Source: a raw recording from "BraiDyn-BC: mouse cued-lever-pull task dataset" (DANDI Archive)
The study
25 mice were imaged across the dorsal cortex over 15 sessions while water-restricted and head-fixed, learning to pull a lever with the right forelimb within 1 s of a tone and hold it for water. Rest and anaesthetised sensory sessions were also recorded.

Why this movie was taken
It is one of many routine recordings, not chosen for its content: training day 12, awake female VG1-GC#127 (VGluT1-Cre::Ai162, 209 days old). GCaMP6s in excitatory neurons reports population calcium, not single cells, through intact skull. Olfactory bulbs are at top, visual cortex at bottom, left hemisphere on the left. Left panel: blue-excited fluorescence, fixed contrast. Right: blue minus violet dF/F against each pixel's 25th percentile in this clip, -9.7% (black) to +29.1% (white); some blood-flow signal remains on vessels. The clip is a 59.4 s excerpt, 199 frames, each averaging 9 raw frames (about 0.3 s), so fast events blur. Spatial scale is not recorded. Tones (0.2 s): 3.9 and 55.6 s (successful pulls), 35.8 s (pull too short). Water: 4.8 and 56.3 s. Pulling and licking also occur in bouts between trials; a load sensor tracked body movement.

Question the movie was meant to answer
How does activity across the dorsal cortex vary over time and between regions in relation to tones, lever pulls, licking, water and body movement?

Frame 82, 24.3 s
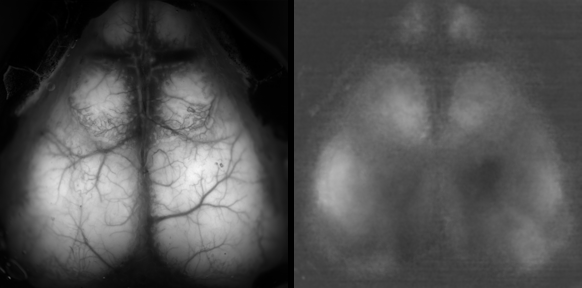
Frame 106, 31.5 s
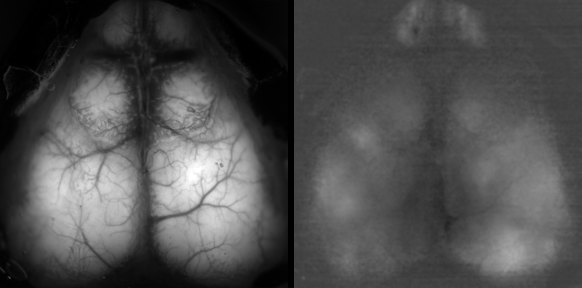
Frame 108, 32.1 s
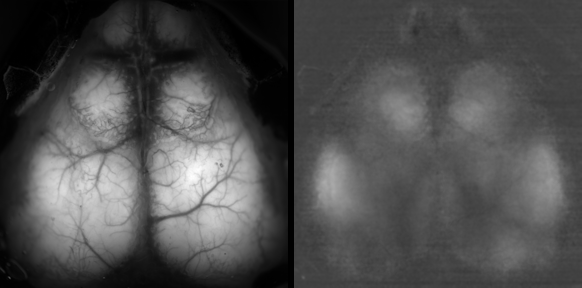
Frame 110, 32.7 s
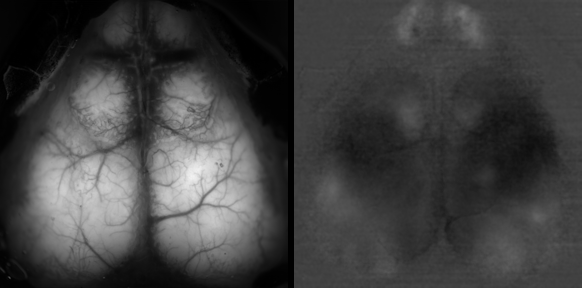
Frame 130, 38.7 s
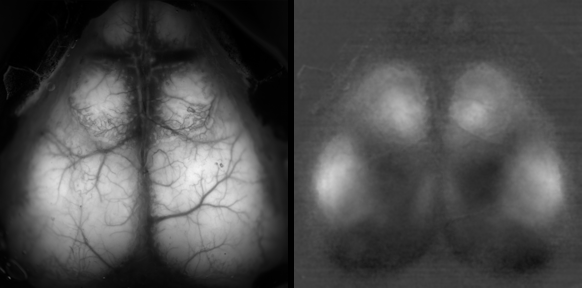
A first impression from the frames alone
Whisker and medial frontal bursts in still periods end in a deep limb and mouth trough. Seen: paired lateral and medial frontal areas rise together at 21.6-21.9, 38.7-39.0 and 54.6-54.9 s, when no licks or pulls are recorded. Limb and mouth cortex is already falling, or falls within about 0.6 s, to or near the display floor (39.6, 55.5-55.8 s). A similar fall follows the 31.8 s burst, but there a pull and licking also stop. Established: whisker sensory and whisker motor cortex are strongly connected. Inference: burst and trough may be one brain event, such as a whisking onset, brief arousal or orienting response that excites the whisker network while limb and mouth areas are withdrawn or inhibited. Loss of movement drive alone does not easily explain troughs that start during a burst more than a second after the last movement.

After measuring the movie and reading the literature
Whisker bursts and limb-cortex dips: link unproven
Between movements, whisker and frontal cortex in this mouse sometimes flash together and limb cortex goes quiet; limb cortex also goes quiet in pauses without a flash, though usually less deeply, so a causal link is unproven.

The decisive tests could not be run: whisker and pupil video, the fine load-sensor trace and raw frame rate were not available. The best substitute, comparing pauses with and without bursts, is inconclusive.

What is seen: in 3 of 3 claimed events (21.6, 38.7, 54.6 s) whisker cortex and a medial frontal patch, probably whisker motor cortex, lit up in both hemispheres with no lick or pull logged. Such bursts occur in pauses in 3 of 4 other awake movies. Brief whisking is the likely cause, by inference; these areas are known to take part in starting whisking.

The limb troughs are also real. Blue-only fluorescence falls with them and inferred violet changes little. Averaging cannot create falls lasting one to two seconds, though order within 0.3 s is lost. But only at 38.7 s does most of the limb fall follow the burst. At 21.6 s limb cortex was already at -6%, and mouth cortex made no trough. At 54.6 s the limb had been falling for almost two seconds.

Is the burst part of the trough? Falls after movement stops are common without one: 24 of 36 burst-free pauses in four awake movies from three mice took limb cortex to -3% or lower. Against my reading, deep falls favour bursts: -5% or lower in 8 of 9 burst pauses and 8 of 36 others. Burst pauses tend to be longer. Allowing for length and starting level leaves a difference of about -1.7% (p=0.068; blue-only p=0.051), with p from 0.10 to 0.33 for limb under other detector settings, and -0.6% (p=0.81) in the main movie alone, where only nine pauses exist.

A moment-by-moment comparison gives one clear case. Limb cortex 0.9 s after the 38.7 s burst was 4.6% lower than predicted, below all 37 same-mouse controls; 54.6 s was at the 5th percentile; two day 4 bursts were unremarkable. In other mice limb cortex rose with the three pause bursts, although it later fell well below its pre-burst level after one of them. During the 24.6 s burst, with movement, limb signal dipped briefly without a deep trough.

I favour two overlapping ordinary processes, decline after movement plus whisking (about 55%), over one coordinated suppressive event (about 25%). Mechanism is untested either way. The dataset paper does not report it in the passages read. The nearest opened result is whisker-triggered orofacial suppression in trained mice; new, if real, would be an uncued limb-cortex version in this mouse. Whisker and pupil video with matched pauses over all sessions would settle it.

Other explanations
A. One coordinated event: whisker network excited, limb cortex withdrawn or inhibited. For: 8 of 9 against 8 of 36 deep dips; 38.7 s excess; limb fell after the pre-burst level in 6 of 9; limb dipped during the 24.6 s burst even with movement; limb-dark/whisker-bright maps recur on day 4. Against: limb already low before the burst in 21.6 s and rec_16130770 27.3 s (minimum at 26.4 s, before the burst); other mice's limb rose with bursts (27.3 s, -5 to +6; 57.9 s, 3 to 16, then -6; rec_16130662 34.8 s, 2 to 8, then -3); day 4 residuals unremarkable (-1.2, -1.3, 22nd percentile; blue +0.3, -1.7); no consistent mouth excess, and mouth was above prediction in several; adjusted test inconclusive. About 25%.

B. Arousal or orienting twitch with a wider undershoot afterwards. For: whisker (-7.5%) and frontal (-5.4%) also undershot at 39.9 s; brief whisking with body twitch and pupil dilation is published. Against: falls begin before the burst. Pupil untested. About 17%.

C. Blood volume or display artefact. Against: blue-only falls, small violet change. About 3%.

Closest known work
Nearest: PMC8285666 (Esmaeili 2021; opened, passages). Same: wide-field imaging; whisker and secondary whisker motor excitation together with transient deactivation of orofacial sensorimotor cortex. Differs: whisker stimulus in trained mice, hit trials, causal for withholding licks; orofacial, not limb. Left as new if real: an uncued burst with a limb-cortex dip.

PMC5196025 (opened, passages). Same: wS1/wM1 role in starting spontaneous whisking. Differs: electrophysiology and optogenetics; no limb cortex in passages read.

PMC13326863 (opened, passages). Same: brief spontaneous whisking outside locomotion, with body twitch and pupil dilation. Differs: auditory cortex.

PMC10120783 (opened, passages). Same: wide-field cortex falls below rest on stopping motorised locomotion; anterior M2 stays raised after spontaneous stopping. Differs: locomotion; in spontaneous stopping the walking increases were maintained, which does not support a general stop-related fall.

PMC10860602 (abstract only): inputs underlying whisking activity in wS1.

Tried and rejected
- Blood volume and display clipping as causes: rejected.
- "No trough without a burst": rejected at -3% (24 of 36), but deep dips are commoner with bursts (8 of 9 against 8 of 36 at -5%).
- My first claim that burst-free pauses explain the troughs fully: withdrawn; it used a lenient cut-off.
- Steepest 0.9 s fall: no clear difference (main -8.3 with, -9.7 without; pooled p=0.11).
- General rule across mice: not supported; other-mouse residuals at +0.9 s about 0, +8.0, +1.8, +3.9.
- Control model at other lags: 29 controls gave limb p=0.012, left blue p=0.063. In a check, 38.7 s was at the 8th percentile at 0.6 s and below all controls at 0.9 and 1.2 s (mouth 4th percentile at 1.2 s); 54.6 s vanished at 1.2 s.
- Detector with a 0.9 s gap, main movie only (2 against 7 pauses): left blue coefficient +12.8, p=0.03, unstable and not used.
- Whisker stimulation under anaesthesia: no limb trough (31.8 s: -0.8 to 13.6%), only about -0.8% for one frame at 3.8 s against rising whisker signal; weak test because of global waves.

